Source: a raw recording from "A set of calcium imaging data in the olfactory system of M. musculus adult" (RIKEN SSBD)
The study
The authors use two-photon GCaMP imaging in living adult mice to record activity at several stages of the olfactory system, during nasal airflow and during odors at several dilutions.

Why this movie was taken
It is one of a series with benzaldehyde/ethyl hexanoate mixtures under periodic or continuous airflow. Here the label indicates mixture 'EHXbz' at 1:10000 (proportions unknown) with periodic airflow, one artificial sniff per 0.6 s (inferred). The signal is from mitral/tufted cells of the olfactory bulb, probably dendrites in glomeruli (inferred); GCaMP (variant not recorded) brightens when calcium rises. Both panels show the same 509 x 24 µm strip. Top: fluorescence in gray. Bottom: dF/F against the mean of 41-46 s: black no change, red to yellow to white increase, blue to cyan decrease. Frames are 0.106 s apart, each the mean of 3 scans, about six per sniff. The excerpt covers 41.0-60.8 s of a 315 s recording. Stimulus times are not recorded; the first of six odor presentations is inferred to begin at about 48 s, from other sampled trials as well. Motion and bleaching are not corrected. The recording was not chosen for its content and may be uneventful.

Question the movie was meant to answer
Does the calcium signal change with the sniff cycle or around the odor presentation, and if so where along the strip, when and in which direction?

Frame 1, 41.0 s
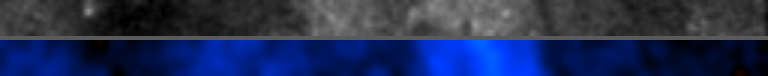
Mitral and tufted cells, the output neurons of the olfactory bulb, each send an apical dendrite into a single glomerulus, where axons of sensory neurons sharing one odorant receptor excite them and local interneurons shape the drive. Spikes and synaptic input let calcium into the tuft, and GCaMP reports that rise with a lag of tens to hundreds of milliseconds. Airflow alone can also entrain these cells, because many olfactory sensory neurons respond to mechanical pressure and each inhalation brings a fresh pulse of input. The experiment supplies artificial sniffs, then a dilute benzaldehyde/ethyl hexanoate mixture, to ask which glomeruli follow the airflow, and whether odor strengthens, suppresses or retimes that rhythm.

No odor is expected yet. The strip is patchy, with denser GCaMP-bearing neuropil separated by dimmer tissue, consistent with several glomeruli. Calcium is below its 41–46 s average along most of the strip, and the deficit is deepest in one brightly labelled patch about 80 µm wide, a plausible size for a single glomerulus, with fairly sharp edges. Its tufts are probably in the trough between sniff-driven calcium rises. One frame cannot separate that from a slower fluctuation or tissue movement; recurrence about every 0.6 s would support it.

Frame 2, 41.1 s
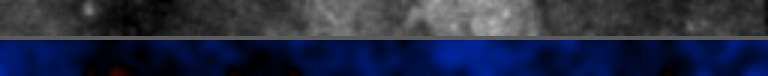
The mitral and tufted cell tufts in the densely labelled patch are regaining calcium quickly. Within a single 0.106 s frame, about half of their deficit disappears and their GCaMP signal brightens, although they remain below the 41–46 s average. A second, dimmer domain recovers almost as much, from about −14% to −4%, while the rest of the strip moves only modestly and unevenly. This favours local rises in calcium over a general brightness change.

A shared upstroke fits sister cells of one glomerulus receiving a common volley. Glutamate from sensory axons, directly and through tufted cells, would depolarise the tufts, and voltage-gated calcium channels and NMDA receptors would admit calcium. The isolated bright spot elsewhere stays in place, so a large sideways shift is unlikely, but a small change in focal depth is not excluded. One step does not yet show a rhythm.

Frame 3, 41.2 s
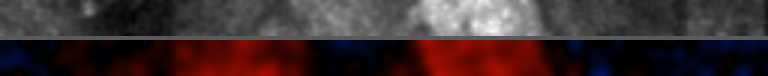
Calcium has now risen above the 41–46 s average in two separate groups of mitral/tufted tufts. The densely labelled patch completes its swing from deficit to excess, and a second domain of similar width, roughly 90 µm, crosses from slightly below average to clearly above it in the same 0.1 s. A weaker, patchier rise appears beside the second domain, on the side away from the dense patch.

Moderately bright neuropil between the two domains stays near average, as does most tissue beyond the dense patch. This selectivity, with fairly sharp edges, argues against a general brightness change, though local focus shifts remain possible. The second domain is dimly labelled, so resting brightness does not predict which tufts respond.

Two glomeruli rising together before the expected odor probably share a volley driven by airflow, while their neighbours receive weaker, later or more inhibited input. Return after about 0.6 s would test this.

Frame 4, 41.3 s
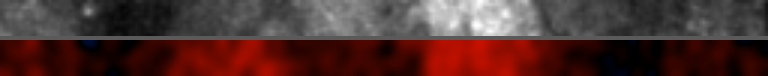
Calcium is still climbing in the tufts of the densely labelled patch and of the second domain, but in smaller steps than during the initial upstroke, so these cells are probably nearing the peak of the volley. The dense patch goes from about +16% to +22% and the second domain from about +12% to +16%, including its flank facing the dense patch. Two glomeruli rising and slowing together fits a shared volley; any difference in their timing is less than this frame interval can show.

Much of the remaining neuropil, including the tissue between the two domains and both ends of the strip, has moved from near or below average to slightly above it. That may be weaker, later input to other tufts, out-of-focus fluorescence, or a small focus shift, so the rise is less selective than it looked at 41.2 s. A dark gap inside the dense patch keeps its place, arguing against sideways movement. About 0.3 s from trough to near-peak fits half a sniff, but a fall must follow.

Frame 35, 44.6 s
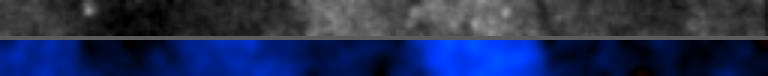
Tufts in the dense patch now show the full cycle. Between 41.3 and 44.6 s they swing six times between about +20% and −25%, once per 0.6 s sniff, as calcium enters with each volley and is then cleared by pumps and buffers, probably aided by local inhibition. Rise and fall each take about 0.3 s. The second domain and the far end beyond it follow with smaller swings. Troughs at 41.0 and 44.6 s are six sniffs apart. Under continuous airflow the same strip shows no such rhythm, so the pulsed airflow drives it, rather than the mouse's own breathing.

Beyond the dense patch's other edge the swings are weaker and peak about 0.1 s later, so that tissue is still near or slightly above average at 44.5 s when the dense patch has already fallen. Slower sensory input or different inhibition could delay those tufts, and different phases argue against strip-wide focus movement. Sniff peaks at the far end vary widely, from +4% at 42.0 s to +26% at 43.0 s, where they briefly exceed the dense patch, so drive to that glomerulus fluctuates without any expected odor.

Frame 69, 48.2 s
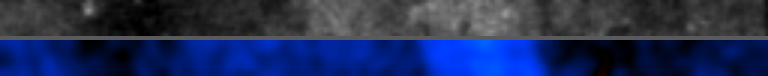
The mitral and tufted tufts are still following the airflow rhythm, and no odor response is visible yet. The dense patch falls from clear calcium excess at 47.9 s to a deep deficit at 48.2 s, closely matching the trough six sniffs earlier. The second domain and the far end beyond it are again below average. A trough of similar depth in the same tufts suggests that sensory drive, calcium clearance and inhibition have changed little there. The far end again varies most, with one large sniff peak of about +23% at 45.4 s followed by peaks of +8%.

The fall is staggered. The dense patch and second domain are already below average at 48.1 s, while tissue just past the dense patch's other edge is slightly above it. Over this interval that tissue peaks about 0.08 s after the dense patch and the outer end about 0.11 s after it, a consistent delay probably set by slower sensory input or different inhibition.

Neuropil between the two domains is slightly lower than at 44.6 s, but that difference is within its usual fluctuation. If odor began near 48 s, it may not yet have reached the receptors or built up a response.

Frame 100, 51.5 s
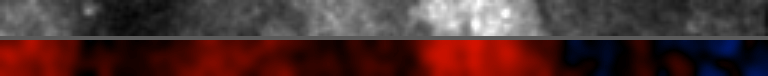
The odor has reached the receptors and splits the strip into excited and suppressed glomeruli. After one ordinary sniff peak at 48.5 s, calcium climbs from 48.8 s in tufts at the far end and in all the tissue past the dense patch's other edge, exceeding +100% by 49.1 s. Neuropil between the domains follows about 0.1 s later, reaching about +115%. These regions peak twice, near 49.1 and 49.6–49.7 s, so sniffs continued and each brought a volley. Only the neuropil between the domains has a clearly smaller second peak (about +65%), perhaps through receptor adaptation or presynaptic inhibition.

Meanwhile the dense patch loses its sniff-locked peaks and sinks to about −38%, well below its usual trough, until 50.0 s. The second domain keeps reduced cycles that stay below average. Under continuous airflow the same odor mixture also lowers calcium in the dense patch at each of two odor pulses, so an airflow halt is unlikely. Odor may reduce firing of this glomerulus's sensory axons, or excited neighbours may inhibit it. In other mice, mitral/tufted suppression nearly always came with reduced glutamate input (PMC8059884).

The rhythm returns in phase by 50.3 s, with two slightly large peaks (+25%). Most excited regions are near baseline by 50.5 s, but calcium lingers just past the dense patch until about 50.9 s.

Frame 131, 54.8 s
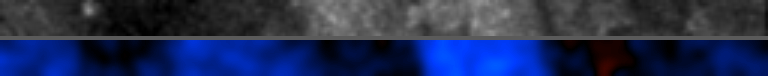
Mitral and tufted cells are back on the airflow rhythm alone, 2–5 s after the odor response ended. Tufts in the dense patch go from calcium excess at 54.4–54.6 s to deep deficit at 54.8 s, a trough 23 sniff periods after the first, and their swing and phase match those before odor. The brief suppression has thus left no visible change in this glomerulus's drive.

The second domain leads slightly: it is nearly back to average at 54.6 s while the dense patch is still clearly high, and across the cycles of this interval it runs about 0.02 s ahead, as it did before odor. Faster sensory input or earlier inhibition could explain so small a lead. Just past the dense patch's other edge, a small area is slightly above average at 54.7 and 54.8 s as its neighbours fall, consistent with tufts that still peak nearly 0.1 s late.

Neuropil between the domains has returned to weak swings around average. The outer end, which was most strongly excited, now averages about 4% below its earlier level and its sniff swings are smaller. Adaptation or lasting inhibition after the odor could explain this, as could drift or bleaching.

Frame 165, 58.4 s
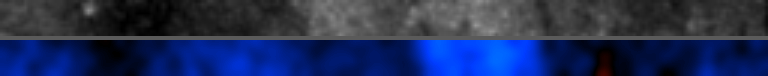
Tufts at the far end beyond the second domain receive one unusually strong sniff volley. At 58.0 s they reach about +33%, above even the dense patch, with a sharp inner edge about 50 µm from the strip's end. They are still high at 58.2 s, near average at 58.3 s and back in their usual trough at 58.4 s, so the gain is in the sniff-locked peak and calcium clears before the next. This is about 9 s after the odor response began and 8 s after it ended, and the preceding sniff peaks there were ordinary (+7 to +14%). The same tufts reached +21 to +26% on single sniffs before odor, against more than +100% during it. A fluctuation in sensory drive or local inhibition is therefore likelier than a delayed odor response. A focus shift is less likely, since the isolated bright spot is as faint in cycles without a large peak.

The dense patch repeats its deep trough 29 sniffs after the first, with rhythm and phase unchanged. Tissue past its other edge again stays slightly high during the fall and peaks nearly 0.1 s late. The second domain's lead persists on average over these cycles, though at 0.01–0.02 s it is too small to judge in any one of them.

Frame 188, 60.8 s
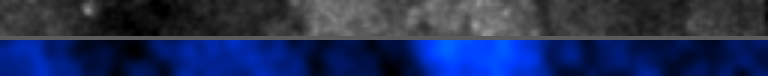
Tufts at the far end beyond the second domain are in a stronger phase of airflow drive: their last four sniff peaks reach about +17 to +27%, and their average is about 5% above baseline. At 60.5 s they again exceed the dense patch, with the same sharp inner edge. They are still somewhat high at 60.6 s, when the dense patch and second domain are near average, then fall below average by 60.8 s. Residual odor explains this poorly, because peaks here were small for several seconds after the odor response; slow changes in receptor excitability, sensory transmission or inhibition are likelier. The isolated bright spot is not fainter at the large 59.7 s peak, so focus movement is not well supported.

The dense patch reaches another deep trough 33 sniffs after the first, its rhythm and phase preserved. Neuropil between the domains and the outer end stay near or slightly below average at the 60.5 s peak, which argues against a strip-wide gain. Past the dense patch's other edge, tissue is still slightly above average at 60.6 s and falls below it by 60.8 s, with swings about 0.1 s behind the dense patch, as before.

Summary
Mitral and tufted cell tufts receive a volley of sensory input with each artificial sniff. Calcium enters their dendrites, then clears before the next volley. The dense patch, probably one glomerulus, swings between about +20% and −25% every 0.6 s and keeps its phase from 41.0 to 60.8 s. A second domain and the far end beyond it follow with smaller swings, the neuropil between the domains follows weakly, and tissue past the dense patch's other edge peaks about 0.1 s late. The rhythm is absent under continuous airflow, so pulsed airflow drives it.

From 48.8 to about 50.0 s the odor splits the strip. The far end, the neuropil between the domains and all the tissue past the dense patch's other edge are strongly excited, each peaking above +100%, with two sniff-locked peaks. Calcium in the dense patch sinks to about −38% and its sniff peaks disappear, and the second domain's cycles shrink below average. The rhythm resumes in phase by 50.3 s.

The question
Yes, the signal changes with both sniff and odor. Sniff modulation is strongest in the dense patch, and its timing differs along the strip. The odor raises calcium in three regions and lowers it in the two regions between and beside them. The excited regions keep cycling with the sniff, and under continuous airflow the dense patch is also lowered at each of two odor pulses, so a halt in airflow does not explain the pause. Whether the suppression is reduced sensory input or inhibition from neighbouring glomeruli is not shown. The far end's larger peaks at 58.0–60.5 s come 8 s or more after the response ended and resemble single large peaks before odor, so they are probably fluctuations in drive. Odor valve times remain unrecorded.

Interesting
1. Calcium in the dense patch sinks below its ordinary trough during odor, so ordinary sniffing probably maintains calcium that never fully clears. In other mice, mitral/tufted suppression nearly always came with reduced glutamate input (PMC8059884), which would favour odor silencing this glomerulus's sensory axons. The deficit is clear, its cause uncertain. Imaging sensory axon terminals or glutamate in the same glomerulus would separate lost input from inhibition.

2. Suppression may be followed by rebound. Under continuous airflow the dense patch overshoots to about +20% after odor and decays over roughly a second; here the first two peaks after odor (+25%) are only slightly larger than usual. Recovery of receptors or synapses from adaptation, or release from inhibition, could cause it. Confidence is moderate for continuous flow and low here. Varying odor duration would test it.

3. The tissue past the dense patch's other edge follows airflow weakly and late, yet responds to odor most strongly, whereas the two glomeruli with clear, early airflow rhythms are suppressed. The far end, early and excited, breaks the pattern. Late phase may reflect different receptors or more inhibition. Confidence in the delay is good and in the link low. Sniff-triggered averages over many glomeruli and odors would test it.

